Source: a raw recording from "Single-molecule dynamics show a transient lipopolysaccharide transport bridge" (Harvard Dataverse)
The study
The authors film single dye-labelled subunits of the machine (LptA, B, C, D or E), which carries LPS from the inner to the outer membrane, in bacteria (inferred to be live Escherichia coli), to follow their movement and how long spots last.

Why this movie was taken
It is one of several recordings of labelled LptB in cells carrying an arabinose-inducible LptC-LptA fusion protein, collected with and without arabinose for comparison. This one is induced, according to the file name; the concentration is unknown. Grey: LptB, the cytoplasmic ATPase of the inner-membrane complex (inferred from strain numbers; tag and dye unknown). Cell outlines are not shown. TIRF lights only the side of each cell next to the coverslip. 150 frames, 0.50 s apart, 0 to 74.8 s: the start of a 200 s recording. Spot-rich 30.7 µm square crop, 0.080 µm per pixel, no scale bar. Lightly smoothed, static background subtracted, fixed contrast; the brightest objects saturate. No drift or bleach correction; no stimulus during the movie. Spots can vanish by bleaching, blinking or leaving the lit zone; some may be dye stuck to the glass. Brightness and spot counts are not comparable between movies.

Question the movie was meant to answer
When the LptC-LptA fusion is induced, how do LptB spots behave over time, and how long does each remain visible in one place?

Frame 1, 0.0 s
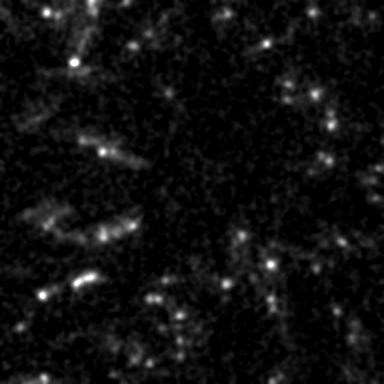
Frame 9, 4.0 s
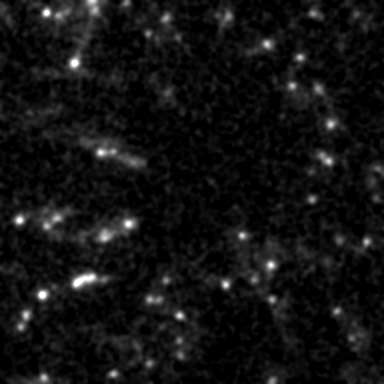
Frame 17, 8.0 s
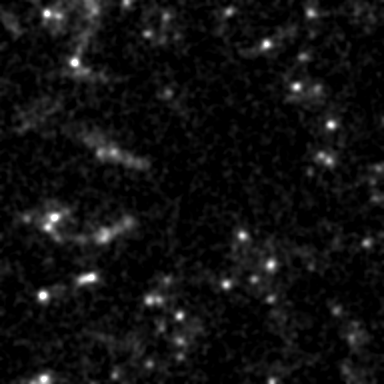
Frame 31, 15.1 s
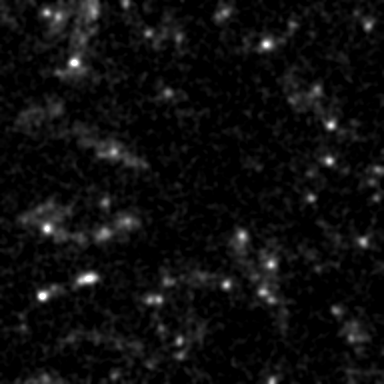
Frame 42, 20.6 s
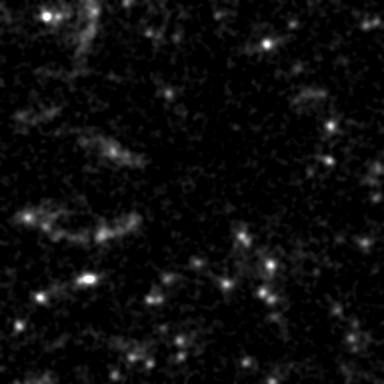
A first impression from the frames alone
Seconds-long and 75 s stays coexist under the same illumination, so most short stays probably do not end by bleaching. Seen: several right-half LptB spots last the whole 75 s, while neighbours under the same light last 2 to 6 s. Earlier tracking notes give a typical visible time near 5 s and a fall in total signal of a little over half. Inference: halving over 75 s corresponds to a dye lifetime of roughly 100 s, and one exponential with a 5 s mean would leave almost nothing at 75 s. The short endings are therefore more likely unbinding, reversible dark states or defocus. This could mean two bridge states, such as a partial and a complete bridge. Caveats: refilling from the unlit side can hide bleaching in the total signal, blinking splits tracks, and long spots may carry several dyes or be stuck dye.

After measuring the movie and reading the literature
Brief and minute-long LptB stays share one illumination
In one field of bacteria, 12 of 54 LptB spots held at the start stayed lit for at least 73 seconds while most newly appearing spots lasted only seconds, so bleaching of a uniform dye cannot explain most short stays; what ends them is untested, and the same mix without inducer gives no good evidence for two kinds of transport bridge.

What cannot be settled comes first: with no second laser power, second frame interval, fixed cells or unlabelled cells, nothing here identifies what ends a stay.

LptB is the ATPase at the inner-membrane end of the LPS transport machine. The first reader saw second-long and movie-long stays side by side. The pixels confirm it. Eleven spots span all 150 frames at steady brightness, and 12 of 54 spots held at the start last at least 73 s. Meanwhile 185 new stays average 5.2 s, and two exponentials beat one (delta AIC 82; 34 with six-second gaps closed). The rate of vanishing falls from 0.27 per second early to 0.013 after 40 s. The mix repeats in four of five other movies, including both uninduced ones; the fifth drifts too far.

For a uniform dye the bleaching argument holds. Spots that have lasted 15 s vanish at only 0.02 per second from all causes, so bleaching would supply roughly 7 to 16% of early endings. Brightness is similar in short and long spots. A mixed dye population would escape this bound.

The rest of the interpretation is weaker. A simulation with one held kind plus slowly diffusing LptB reproduces the double exponential (mean 5.7 s, delta AIC 54), so two lifetimes are not two bridge states. Such diffusers also reproduce the reappearance of spots at the same place, seen after 21 of 82 real endings, so that does not prove blinking. However, real short stays barely move more than long ones, unlike the simulated diffusers. Released signal was not detected around 44 short endings; injected controls show that a release of 0.4 of the spot would probably have been seen and 0.2 might not. The pooled surround even falls, unexplained. The requested single-step test has only 18 stays in this movie and is undecided.

Processing: nothing is projected or time-averaged in the movie, but the spot-rich crop favours bright objects, 150 of 400 frames cut off long stays, smoothing and clipping trim faint spots and shorten tracks, and saturation (0.04% of pixels) may hide steps in the brightest spots. Most of the 11 long spots are below that level. Processing could distort lifetimes but does not create minute-long steady spots beside brief ones.

Nearest opened work is GRID, which already treats mixed lifetimes and states that bleaching and dissociation are indistinguishable in tracking. The source paper is unread; its record says spot lifetimes were its purpose. Verdict: a real, repeated mixture; an assumption-bound case against uniform bleaching; mechanism untested; no evidence for distinct bridge states.

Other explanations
1. One dye, one bleaching rate for all endings (under 5%): rate falls with age in 5 of 5 usable movies.
2. Mixed dye population, part bleaching fast (about 20% as main cause): similar amplitudes argue only weakly against it; survivors select stable dyes.
3. Blinking or threshold flicker (certainly contributes, about 25% as main cause): 21 of 82 endings are followed within 5 s by a spot at the same place, 4 of 82 in an equal-area ring, 6 of 82 at the same place 10-15 s later. But simulated diffusers without blinking give the same excess (57/154 against 16/154), so it is not specific.
4. Slow-moving LptB entering and leaving the linking radius (about 25%): reproduces the fits and reappearance; step sizes argue against it alone.
5. Unbinding into the surrounding membrane (not shown): in this movie surrounding gain after 44 short endings is 0.01 [-0.20, 0.22] of the lost spot. Injected controls recover 0.17 [-0.11, 0.43] for 0.2 and 0.41 [0.14, 0.69] for 0.4: a 0.4 release is disfavoured, 0.2 is not excluded. Pooled, the surround falls (-0.41 [-0.60, -0.22], includes other4), while injected zero gives 0.05; that negative is unexplained.
6. Long spots as glass-stuck dye (about 20% for a subset): all 15 long spots lie beside above-median cell glow, but the field is crowded.
7. Several dyes per long spot: two equal independent dyes lengthen life only 1.5-fold (arithmetic).
8. Two bridge states: no test separates them from other held LptB; same mixture in 2 of 2 uninduced movies.

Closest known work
Nearest opened: PMC7000831 (GRID, passages). Same: live-cell single-molecule stays as several superimposed rates; it states that bleaching is indistinguishable from dissociation in single-molecule tracking and separates them with several time-lapse intervals. Differs: transcription factor on chromatin, and our data have one interval.
PMC9972910 (passages): long-lived Lpt bridges in proteoliposomes, LptC mediating stable bridges; no live-cell stay times.
PMC12498426 (passages): transient LptC-LptF interactions by NMR; cites the source paper.
PMC4968397 (abstract only): CaMKII, several binding modes in TIRF, long-lived tracks, diffusion out of the lit zone setting track lifetimes.
PMC10842706 (source): not opened.
Left as new: at most the age-dependent loss of LptB spots in these cells with and without the fusion, and possibly not even that, as the source is unread.

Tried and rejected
Frame-shuffled tracking as a negative control: uninformative, persistent sites survive shuffling. First release test confounded by bleaching slope; detrended version with injected control is weak. Reappearance as proof of blinking: rejected, simulated diffusers give it too. Single-step selection in this movie: 18 stays, undecided; it also passes many simulated diffusers. Movie other4: rejected for drift; its tracks enter the pooled release figures of a check and the induced pool of a check, replaced in a check. Fitted slow times beyond 75 s not used. Induction effect size: not judged, as only two uninduced fields of very different density.

